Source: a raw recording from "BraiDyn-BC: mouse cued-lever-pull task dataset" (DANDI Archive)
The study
A shared dataset in which 25 water-restricted, head-fixed mice were imaged over 15 sessions while learning to pull a lever with the right forelimb within 1 s of a tone and hold it for water. It was collected to relate cortex-wide activity to movement and to behavioural change during learning.

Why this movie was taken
One recording of many, not chosen for its content: male VG1-GC#60 (VGluT1-Cre::Ai162, 129 days), awake, training day 15 of 15. Wide-field imaging through intact skull; GCaMP6s in excitatory neurons reports population calcium, not single cells. Olfactory bulbs top, visual cortex bottom, left hemisphere left. Left panel: blue-excited fluorescence, fixed contrast, motion-corrected. Right panel: blue minus violet dF/F, against each pixel's 25th percentile in this clip, -3.6% (black) to +18.9% (white); some blood-flow signal remains on vessels. Clip 0 to 59.4 s, 199 frames, nine raw frames averaged each (about 0.3 s). No spatial scale. Tones followed by successful pulls: 3.8, 45.0, 58.3 s; water: 4.1, 45.4, 58.6 s. Longer lever pulls: 4.5-6.7, 7.0-8.4, 12.1-13.6, 32.1-33.4, 45.3-47.7, 51.1-53.3 s; brief ones between. Licks: 4.1-6.2, 7.0-7.5, 12.6-13.3, 14.5, 32.2-33.1, 45.3-46.2, 51.6-52.7, 58.6-59.3 s.

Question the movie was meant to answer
Does activity across dorsal cortex change around tones, pulls, licks and water, and if so where and when?

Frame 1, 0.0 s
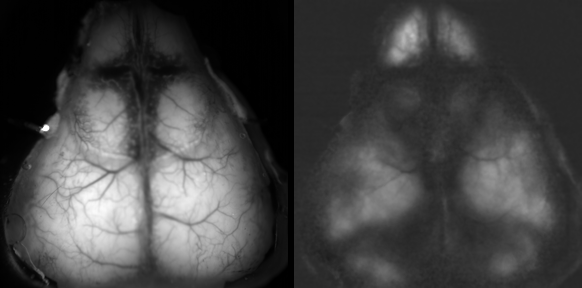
The system is the dorsal cortex of an awake, trained mouse, seen through intact skull: olfactory bulbs, then frontal and motor cortex, somatosensory cortex, midline retrosplenial cortex, and visual cortex at the back. Excitatory neurons carry GCaMP6s, so when many fire together, calcium enters and regional fluorescence rises. The signal pools somata, dendrites and axons, mostly from upper layers, and GCaMP6s decays over about a second, so it trails spiking. In other work, a learned cued pull recruits auditory, motor and forelimb sensory areas, while licking engages orofacial areas. This clip tests whether tones, pulls, licks and water shift activity here.

Nearly 4 s before the first tone, the cortex is already active and patterned. Both somatosensory territories, probably limb and trunk areas reaching laterally toward whisker cortex, stand well above their own low baseline, as do both olfactory bulbs and smaller patches in posterior, probably visual, cortex. Frontal cortex is only faintly raised, and the midline and retrosplenial cortex is near baseline. The near mirror symmetry argues against a purely right-forelimb command, which should favour the left hemisphere. Spontaneous movement, whisking with sniffing, or shared arousal could drive this; the frame cannot separate them. Dark lines within the active areas follow vessels, where haemoglobin distorts the reading.

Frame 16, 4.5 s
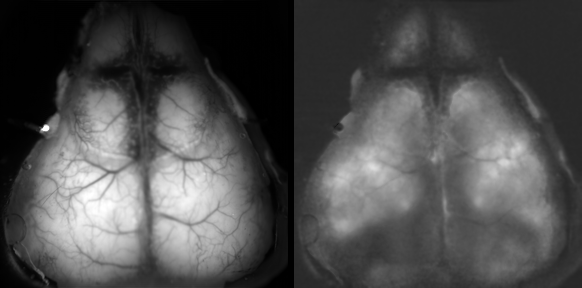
The cortex moves from a fading spontaneous episode into a broad task response. Lateral and left forelimb somatosensory activity halves within about 0.6 s, the olfactory bulbs by 0.9 s, and the left medial patch, probably hindlimb and trunk, only after 2 s, so the drive ends region by region. Lateral frontal cortex dips below its reference level around 1.5 s, from quieter neurons or residual blood-volume signal. Visual cortex then rises in a brief event that peaks at 3.3 s and is largely over by 3.6 s, before the tone; visual input, an eye movement or a state change might drive it.

All regions start to rise at 3.9 s, as the first brief pull follows the tone. By 4.5 s, after water and first licks, frontal-motor and somatosensory cortex have risen strongly on both sides, while medial posterior cortex stays comparatively low. Forelimb command and touch, licking and reward arousal probably combine here; within 0.7 s of the tone, this slow indicator cannot separate them. The bilateral pattern fits licking and whole-body movement better than right-forelimb drive alone. The sharp midline line follows vessels and should not be read as neural.

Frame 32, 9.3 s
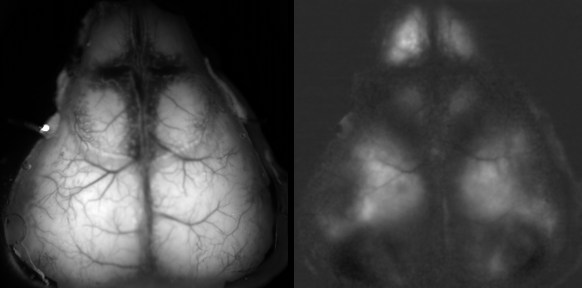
The cortex sustains its movement-related response through two long pulls, then lets it go unevenly. Focal activity in anterior somatosensory cortex, probably forelimb territory, peaks first on the right at 5.1 s and then declines there, while the left focus holds a high plateau from 5.7 to 7.5 s, through the first hold, the short release and the start of the second pull. That sustained left focus fits touch and proprioception from the working right forelimb; the early right peak shows the other limb or body posture also contributes.

Frontal-motor activity outlasts the final licks at 7.5 s, so licking alone cannot sustain it. It weakens by 8.4 s, when the lever is released, and is mostly gone by 9.3 s. Medial somatosensory cortex, probably hindlimb and trunk, stays active, perhaps from postural movement.

The olfactory bulbs follow licking rather than frontal cortex. They are weak during the first licking bout, climb to about 10% by 7.2 s while frontal cortex is still strong, dip at 7.5-7.8 s around the second bout, then recover by 8.4 s. Licking may interrupt sniffing. Lateral visual cortex falls below reference, through reduced firing or residual blood-volume signal.

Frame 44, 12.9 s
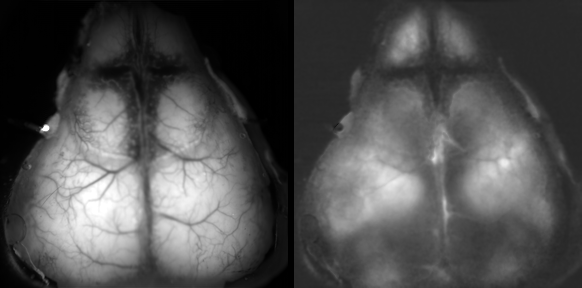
The cortex quiets between pulls, then is recruited again by a self-initiated one. Somatosensory activity fades on both sides from 9.3 to 10.8 s, as expected when firing drops and calcium clears over a second or two. Posterior, probably visual, patches appear first on the left at 11.1 s and then on both sides by 11.7 s, before the long pull, so visual input or a state change may drive them.

The left forelimb focus climbs before the pull, from about 2% at 10.8 s to 4.5% at 11.7 s, while its right counterpart stays flat. This fits preparation or early reaching by the right forelimb. In other work on self-initiated lever pulls, limb somatosensory cortex was the area that best predicted the coming pull (PMC9671502). Both sides then rise steeply by 12.3 s, after the pull begins at 12.1 s and before licking at 12.6 s, and the response spreads into frontal-motor cortex by 12.9 s.

With no rewarded tone or water here, movement and its sensory feedback are probably enough to drive this response, though licking may add to the later part. The right hemisphere again has a bright anterolateral focus, so both sides of the body are probably engaged. The olfactory bulbs brighten as well. Midline vessel signal probably reflects motion or blood flow.

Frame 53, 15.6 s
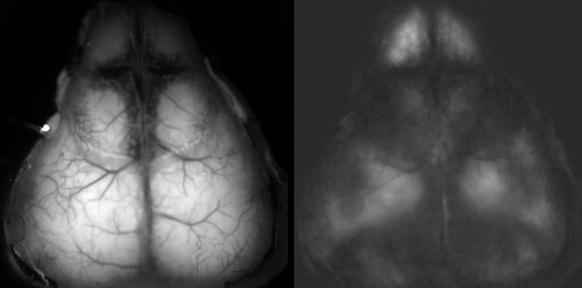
The cortex starts to let go of its response after lever release at 13.6 s, but a brief second pull at 14.3-14.9 s, with a single lick at 14.5 s, drives it up again. Frontal-motor activity roughly halves between 13.2 and 14.1 s, rebounds at 14.7-15.0 s and falls to near baseline by 15.6 s. The rebound in forelimb somatosensory cortex is larger on the left, where the signal returns to about 13%, than on the right, where it reaches only 10%, as expected if the working right forelimb supplies the feedback. The right anterolateral area stays bright until 15.0 s, so it follows this second movement rather than the first release.

Medial somatosensory cortex, probably hindlimb and trunk, remains active on both sides at 15.6 s, and the olfactory bulbs stay bright. This repeats the 9.3 s pattern and again points to a bulb drive separate from frontal cortex, perhaps sniffing.

The midline streak brightens with the first pull and licks, dims between the two movements and returns with the brief pull and lick, so motion or blood signal tied to either could cause it. Frontal activity outlasts the streak at 15.0 s, which supports a neural contribution there.

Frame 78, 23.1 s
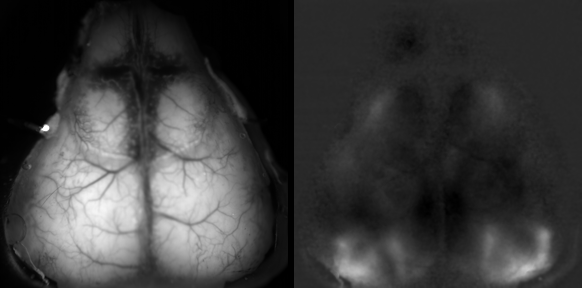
The cortex winds down, responds to a brief pull at 19.2-19.6 s, then switches to a posterior, visual state with no tone, lick or pull to explain it. Somatosensory activity ebbs by 16.8 s, and a faint frontal-motor rise of 1-2% follows at 17.7-18.6 s. The pull then drives somatosensory cortex to a peak at 19.8 s, stronger at the left forelimb focus (10%) than the right (8%), with only a weak frontal response. The left bias fits right-forelimb feedback. Medial foci, probably hindlimb and trunk, decay slowly, and the olfactory bulbs brighten about a second later, by 20.7 s, when frontal cortex is near baseline. Whisking with sniffing or a postural shift after the pull could drive this later phase.

Bulbs and somatosensory cortex then drop by 21.9 s as visual cortex rises on both sides. Its margins are brighter than its centre from the start and still at 23.1 s, perhaps higher visual areas around a quieter primary area, while retrosplenial cortex falls below reference, through less firing or residual blood signal. Little body movement is recorded here, so visual input, eye movement or quiet-state activity could drive this. The next long pull is 9 s away.

The midline streak returns at 19.2-19.5 s with the pull but without licks, so it is not specific to licking.

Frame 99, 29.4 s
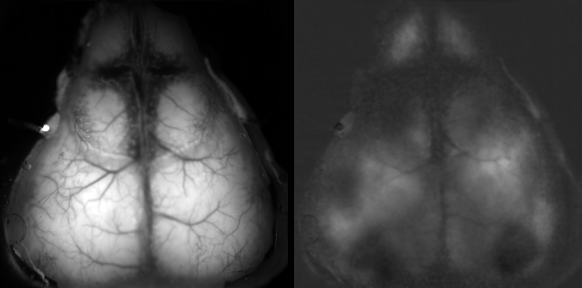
The cortex alternates between brief movement-like events and visual events. Brief lever pulls at 23.6, 26.5 and 29.0-29.2 s are each followed within about half a second by a rise in medial and forelimb somatosensory cortex together with the olfactory bulbs, at 24.0, 26.7-27.0 and 29.4 s. This repeated order makes movement the likely trigger and ties the bulb rise to it, perhaps through whisking with sniffing, which are linked by brainstem breathing circuits in other work (PMC4887653). Frontal-motor cortex responds only weakly.

Between pulls, visual cortex brightens abruptly on both sides at 24.9 s, to about 10% on average, and again at 28.5 s, with a small posterior flash at 27.6 s. Retrosplenial cortex rises with the two larger events while somatosensory cortex falls below reference. Retrosplenial cortex was low during the visual activity at 23.1 s, so the two are not locked together. Little body movement is recorded around 24.9 s, which fits quiet-state activity, though eye movement or visual input remains possible and residual blood signal could deepen the troughs.

By 29.4 s somatosensory activity spreads laterally on both sides. It is strongest in the right forelimb and anterolateral area, on the same side as the pulling limb, so bracing or left-limb movement probably accompanies the pull. Primary visual cortex dims after its event.

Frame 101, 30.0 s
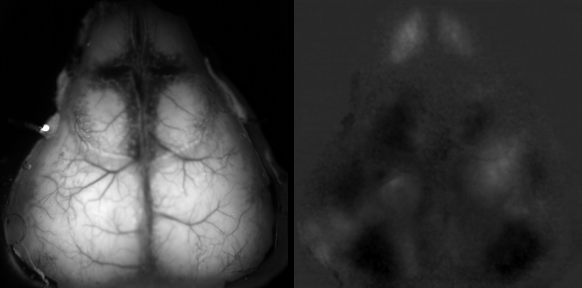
The cortex drops out of its response to the brief 29.0-29.2 s pull within 0.6 s, faster on the left than on the right. At 29.7 s the left somatosensory response has already narrowed to a medial patch, probably hindlimb or trunk, while the right forelimb and anterolateral area stays strong. By 30.0 s both have faded, with the right still brighter. This lopsided remnant suggests lingering input from the left side of the body, probably a limb or posture, rather than the lever-pulling right forelimb.

Frontal-motor cortex falls slightly below reference in patches on both sides, deeper on the left, and the visual troughs deepen. With a pull 2.1 s away, frontal cortex shows no preparatory rise yet. The right forelimb signal falls from about 8% to 3% in 0.3 s, steep for GCaMP6s clearance alone, so residual blood signal could deepen the troughs.

The olfactory bulbs dim by about a third from 29.7 s and outlast most somatosensory activity, so the two are only loosely paired; continued sniffing could sustain them.

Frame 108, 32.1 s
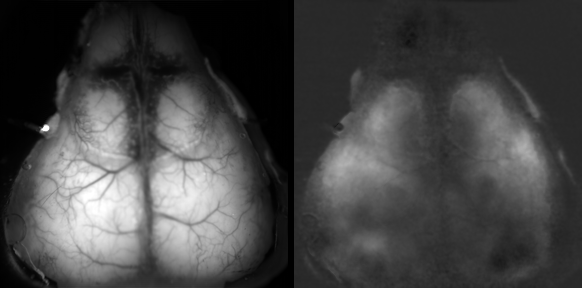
The cortex moves from a quiet trough into a frontal and visual event, then into a self-initiated pull. After the broad low at 30.3 s, anterolateral frontal cortex, probably secondary motor or orofacial motor areas, and visual cortex start to rise on both sides by 30.6 s and peak together at 30.9 s, visual cortex at about 10% and frontal cortex at about 6%. That is over a second before the pull and first lick. No brief pull is logged in this gap and little body movement is recorded, so preparation is plausible, though orofacial or eye movement or a state change could also explain it.

At 31.2 s the visual centres have dimmed more than their margins and the midline retrosplenial strips are raised. Medial somatosensory cortex, probably hindlimb and trunk, and the olfactory bulbs sit below reference, perhaps during stillness and reduced sniffing, though residual blood signal could deepen both.

Lateral somatosensory activity builds over 31.5-31.8 s, before the logged pull, while anterolateral frontal cortex stays raised, and both are strong at 32.1 s as most visual activity fades. Reaching or early mouth movement may supply this input. The low bulbs show that they need not follow frontal cortex.

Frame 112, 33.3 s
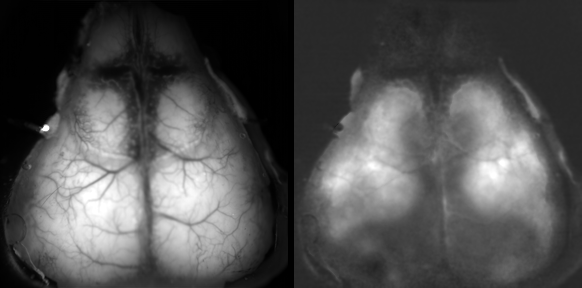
The cortex builds a full movement response during the pull and licking bout, and its centre of activity shifts from lateral to medial somatosensory cortex. Frontal-motor cortex strengthens early on both sides and then holds, while the left lateral focus peaks around 32.7-33.0 s, fitting early orofacial or forelimb feedback. Medial somatosensory cortex, probably hindlimb and trunk with nearby forelimb territory, climbs more slowly and is strongest at 33.3 s, especially on the right. This late rise suggests bracing or a postural shift while the lever is held. The right-sided bias again argues against working-forelimb drive alone.

Medial frontal and retrosplenial cortex stay comparatively low, so the response remains regional. The bulbs stay weak, showing that strong medial somatosensory activity need not recruit them, which loosens their earlier pairing.

Signal along the midline sinus and its branches appears with licking and weakens by 33.3 s, just after the last lick. Somatosensory cortex keeps rising, so motion or blood signal alone is unlikely to explain it.

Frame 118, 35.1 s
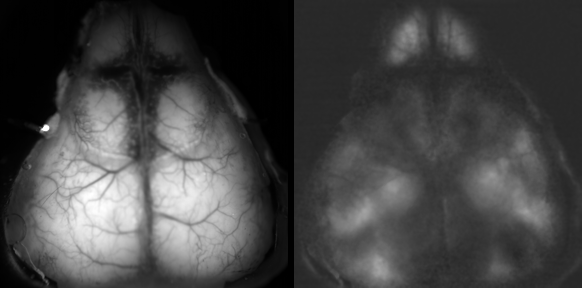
The cortex carries its response past lever release at 33.4 s into a brief second pull at 33.7-34.2 s, then lets it go, while a separate drive recruits the olfactory bulbs. Medial somatosensory cortex peaks at 33.9 s on both sides, reaching about 18%, as this second pull begins. Activity then concentrates in a band reaching posterolaterally, probably into whisker barrel cortex. The bulbs switch on at 33.6 s, are bright by 33.9 s and hold at about 12% through 34.8 s, halving by 35.1 s. With licking over at 33.1 s, this fits renewed whisking with sniffing, though neither behaviour is recorded.

Frontal-motor cortex fades to near baseline by 35.1 s with only a brief pause around 34.5 s, so the second pull, made without licking, does not re-engage it strongly. Posterior, probably visual, patches emerge from 33.9 s, stronger on the left, and persist as the rest fades.

This is the third time bulbs and somatosensory cortex have outlasted frontal cortex after a long pull, so the bulb rise may depend on behavioural phase. The midline sinus turns from bright to dark at 33.6 s while the cortex around it stays bright, so motion or blood signal probably causes the switch.

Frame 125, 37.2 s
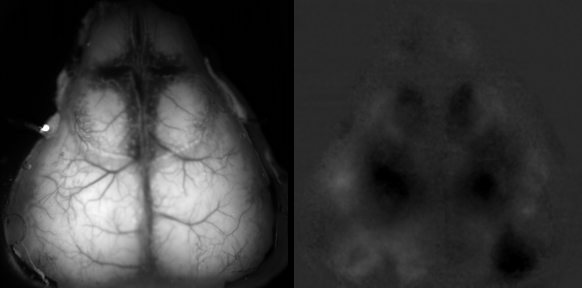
The cortex finishes its post-pull response, passes through a brief visual-retrosplenial event, then settles into a trough, with no tone, lick or pull and little body movement. The olfactory bulbs and lateral somatosensory cortex fade together over 35.1-36.0 s, as expected if whisking and sniffing stop. Compact medial foci, probably hindlimb or trunk, outlast them, especially on the left.

By 36.6 s visual cortex is bright on both sides, strongest on the left at about 12%, and retrosplenial strips rise. The bulbs and forelimb somatosensory cortex lie below reference, while the medial foci have only returned to it. This resembles 25.2 and 31.2 s, making a recurring quiet-state pattern more likely, though visual input or eye movement remains possible.

The visual rise largely collapses by 36.9 s, steep for GCaMP6s clearance alone, so blood signal may contribute. By 37.2 s medial somatosensory cortex has sunk well below reference on both sides, and medial frontal-motor and right lateral visual cortex are low too. The trough means less signal than this clip's baseline; it does not prove active inhibition.

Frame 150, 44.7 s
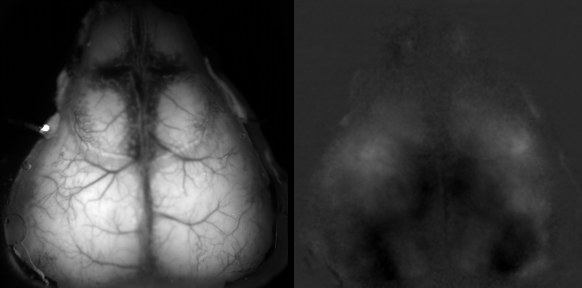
The cortex cycles through quiet and active phases paced by two brief pulls, and is already partly in a movement-like state just before the tone at 45.0 s. The medial somatosensory trough is deepest at 37.8-38.4 s. A pull at 38.8 s is followed at 39.0 s by a somatosensory rise with the olfactory bulbs, both fading by 39.6 s. Visual cortex then fires a strong, brief event at 39.9 s, about 11% on both sides. Somatosensory cortex is re-engaged by the 40.2-40.4 s pull, peaking at 40.5-40.8 s with a much weaker bulb rise. Pairing of bulbs and somatosensory cortex is thus not confined to long pulls, but its strength varies.

By 42.3 s bulbs and somatosensory cortex are well below reference, while visual and anterolateral frontal cortex and the midline strips are raised. A second visual event at 42.9 s recruits retrosplenial cortex. Activity then spreads through frontal, lateral and medial posterior cortex at 43.5 s. By 44.7 s it centres on lateral somatosensory and adjoining frontal-motor cortex, with visual and retrosplenial cortex low.

This resembles the sequence before the 32.1 s pull. Because it precedes the tone here, the tone cannot have started it. No pull is logged between 40.4 s and the tone, so anticipation, spontaneous movement or a state change could.

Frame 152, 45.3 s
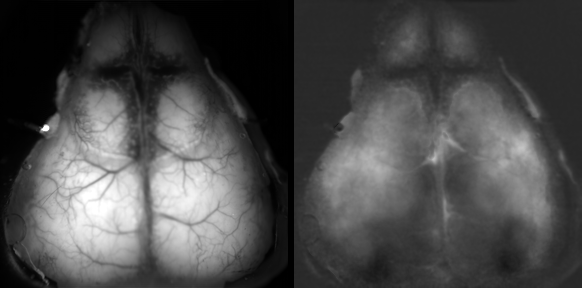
The cortex turns its pre-tone movement-like state into a full task response within about 0.6 s of tone, pull and first lick. Lateral somatosensory cortex and adjoining frontal-motor cortex strengthen by 45.0 s from the foci already active before the tone, so the cue adds to an ongoing state rather than starting from rest. By 45.3 s frontal-motor cortex is broadly active on both sides. Reaching, forelimb feedback and mouth movement probably combine here, with water arriving too close in time to separate.

Activity along the right posterolateral margin could include auditory cortex, but it was faintly raised before the tone and continues into probable whisker cortex, so it is not a clean sound response.

The olfactory bulbs rise modestly, to about 4%, at 45.3 s, perhaps through sniffing; they were near reference at the start of the 32.1 s pull. Medial posterior and visual cortex remain lowest, though their troughs lighten. Midline vessels brighten sharply, so motion or blood signal probably inflates the part of this step nearest the midline; the frontal and somatosensory rise is much broader than the vessels.

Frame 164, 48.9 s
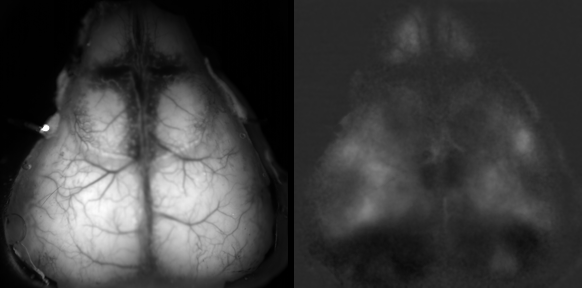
The cortex reaches its full response to the rewarded pull, then narrows it as licking ends and the lever is released. Frontal-motor and somatosensory cortex are strong on both sides by 45.9 s, during licking. Frontal activity eases after the last lick at 46.2 s, to about half by 48.0 s, and is low by 48.9 s.

The left anterior somatosensory focus, probably forelimb territory, stays near its maximum from 45.9 to 47.4 s, while its right counterpart declines after 46.5 s. With the lever still held and licking over, this is the clip's better evidence for right-forelimb feedback, though posture could contribute.

The olfactory bulbs fall to reference by 46.2 s as licking ends, return from 46.8 s and are bright by 47.7-48.3 s, alongside a band toward probable whisker cortex. Their return precedes release at 47.7 s, so it may follow the end of licking, perhaps through renewed sniffing and whisking.

By 48.9 s most activity is well down but not gone: the left forelimb focus and the posterolateral bands stay raised, as do the bulbs and a right anterolateral focus. Visual cortex falls below reference except for a small right patch; residual blood signal could deepen that trough.

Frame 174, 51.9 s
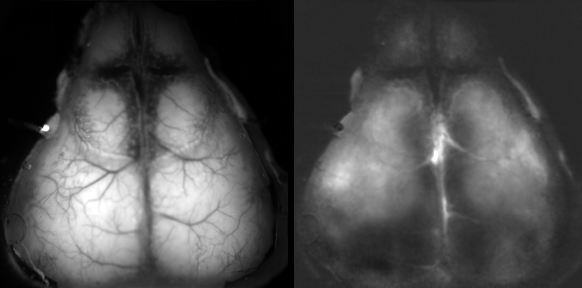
The cortex passes through quiet into a visual event, then a self-initiated pull. The remaining somatosensory and olfactory bulb activity is gone by 49.5 s.

Visual cortex rises modestly on both sides at 50.1-50.4 s, more on the left, while the bulbs fall below reference, followed by left medial somatosensory cortex, probably hindlimb or trunk. Faint anterolateral foci on both sides persist as visual activity falls. Right lateral somatosensory cortex joins them at 51.0 s, as the pull begins at 51.1 s, so that step cannot be separated from the movement itself. Posterior activity followed by anterolateral activity also preceded the 32.1 s pull and the 45.0 s tone, but the build-up here is weaker, and visual events also occurred without long pulls, so preparation stays unproven.

Frontal-motor and somatosensory cortex rise broadly at 51.3 s, before licking, then strengthen by 51.9 s with a left lateral peak, perhaps forelimb or orofacial feedback. The midline vessels light up at pull onset, before the first lick at 51.6 s, so motion or blood signal there accompanies the movement, not licking alone.

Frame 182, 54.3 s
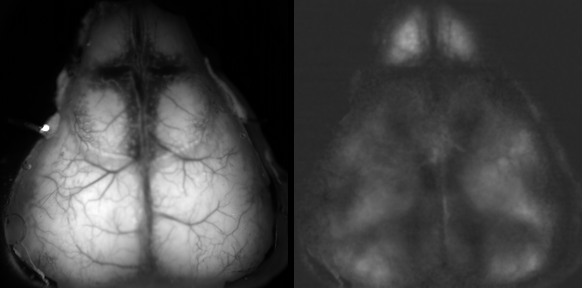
The cortex peaks late in the pull and licking bout, then hands over to the olfactory bulbs and posterior cortex. Frontal-motor and somatosensory activity is strongest at 52.5-52.8 s. The left lateral focus, probably orofacial or forelimb, leads and peaks at 52.5 s. A second, more medial left focus, probably forelimb cortex, peaks at 52.8 s and fades around release at 53.3 s, fitting feedback from the working right forelimb, though strong right-sided activity implies wider body involvement.

The bulbs are low during later licking, climb clearly by 53.1 s, after the last lick at 52.7 s but before release, and stay bright through 54.3 s. This repeats the order of the previous long pull, so the end of licking, perhaps with renewed sniffing, is a likelier trigger than release. A band toward probable whisker cortex accompanies them.

Visual patches also appear at 53.1 s, stronger on the right, and persist as frontal activity fades to a few per cent by 54.0 s, as after the 32.1 s pull. Posterior cortex therefore rises before the lever is released, alongside the bulbs, rather than after the movement response has ended.

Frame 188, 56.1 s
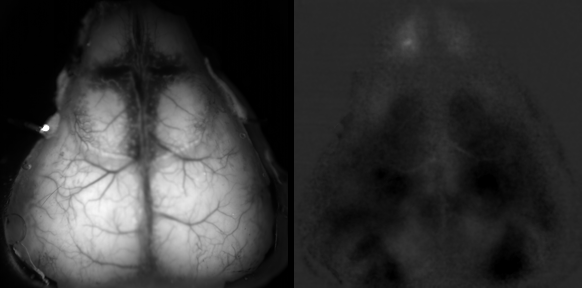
The cortex finishes its post-pull response, then fires an abrupt visual-retrosplenial event with no tone, lick or pull to explain it and little body movement recorded. Somatosensory activity fades over 54.6-54.9 s, with the right side lasting longer, and the olfactory bulbs dim gradually, as expected if movement and sniffing subside.

At 55.2 s visual cortex brightens strongly on both sides, to about 13% on average and most on the left, together with retrosplenial cortex and a medial strip farther forward, while lateral frontal-motor and somatosensory cortex drop below reference. Visual input, an eye movement or a quiet-state event could drive this.

The visual centres, probably primary visual cortex, dim first, leaving raised margins by 55.8 s and deep troughs by 56.1 s. The ring at 31.2 s likewise followed a filled event, so rings can be a late phase. The 23.1 s ring differs: its margins led from the start, so higher visual areas may also be active on their own. This decline is steep for GCaMP6s clearance, so blood signal may deepen the troughs.

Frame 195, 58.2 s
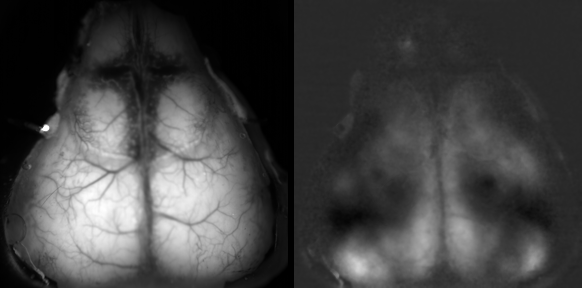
The cortex fires a second visual event, then shifts toward retrosplenial and sensorimotor activity around the tone at 58.3 s. Visual cortex swings from trough to bright on both sides by 56.4 s, strongest on the right, as somatosensory troughs deepen. Anterolateral frontal cortex, probably secondary motor or orofacial, peaks around 56.7-57.0 s and fades by 57.6 s. With no lick or pull then and little body movement recorded, an eye movement, orofacial movement or quiet-state event could link the two.

Visual centres again dim first, leaving raised margins by 57.0 s, which supports a late ring phase for filled events. Retrosplenial cortex then climbs through 58.2 s while lateral visual margins stay bright, so it follows its own, slower course here.

A right-biased lateral somatosensory and adjoining frontal-motor band is barely raised at 57.9 s, by about 1-2%, and becomes clear only at 58.2 s, an interval that overlaps the tone. Anticipation or spontaneous movement could have started it, but unlike at 45.0 s a response to the tone cannot be excluded. The olfactory bulbs dim almost to reference, perhaps as sniffing slows.

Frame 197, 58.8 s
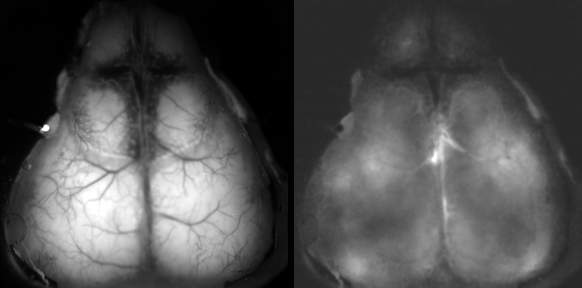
The cortex enters a third cued task response, moving from retrosplenial-visual to sensorimotor activity within about 0.5 s of the tone. At 58.5 s, as the lever moves and licking starts at 58.6 s, frontal-motor cortex and the right lateral somatosensory band rise while retrosplenial cortex and the lateral visual margins are still near their brightest. By 58.8 s, with water delivered and licking under way, those posterior areas have begun to dim and somatosensory cortex is strong on both sides.

The left hemisphere, almost flat before the tone, gains two foci, probably forelimb and, more laterally, orofacial cortex. Their appearance after the tone fits right-forelimb feedback and licking. The right-sided band had a slight head start, too small and too close to the tone to show that the cue adds to an ongoing state, as it did at 45.0 s. The olfactory bulbs rise a little, perhaps through sniffing, as at the 45.0 s trial.

The deep troughs lighten everywhere as midline vessels brighten, so motion or blood signal may inflate the global part; the focal rises are more convincingly neural.

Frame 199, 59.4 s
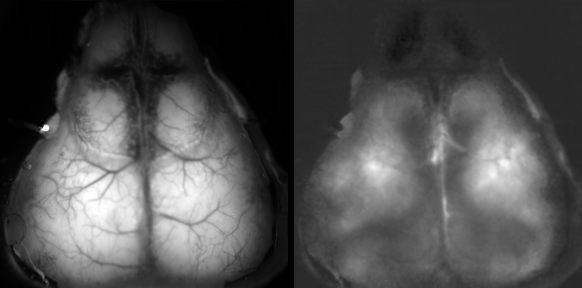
The cortex builds its third cued response while licking continues to 59.3 s, as the olfactory bulbs drop out. Somatosensory activity strengthens at the left forelimb focus by 59.1 s. It then grows most on the right by 59.4 s, where two foci stand out and signal spreads back toward probable hindlimb or trunk cortex. Lateral frontal-motor cortex stays raised. Forelimb feedback, licking and bracing could combine here; the strong right side again argues against right-forelimb drive alone. Midline vessel signal fades as these foci rise, so motion or blood signal is unlikely to explain them.

Retrosplenial cortex and the lateral visual margins keep fading but are still raised by about 5%, so the posterior-to-sensorimotor handover is incomplete when the clip ends.

The bulbs remain raised at 59.1 s but fall below reference by 59.4 s. They were also low late in the 45.0 s trial's licking and during the 51.1 s pull's licking, so a changed breathing or sniffing rhythm is plausible. The fall is too steep for GCaMP6s clearance alone, so blood signal may contribute.

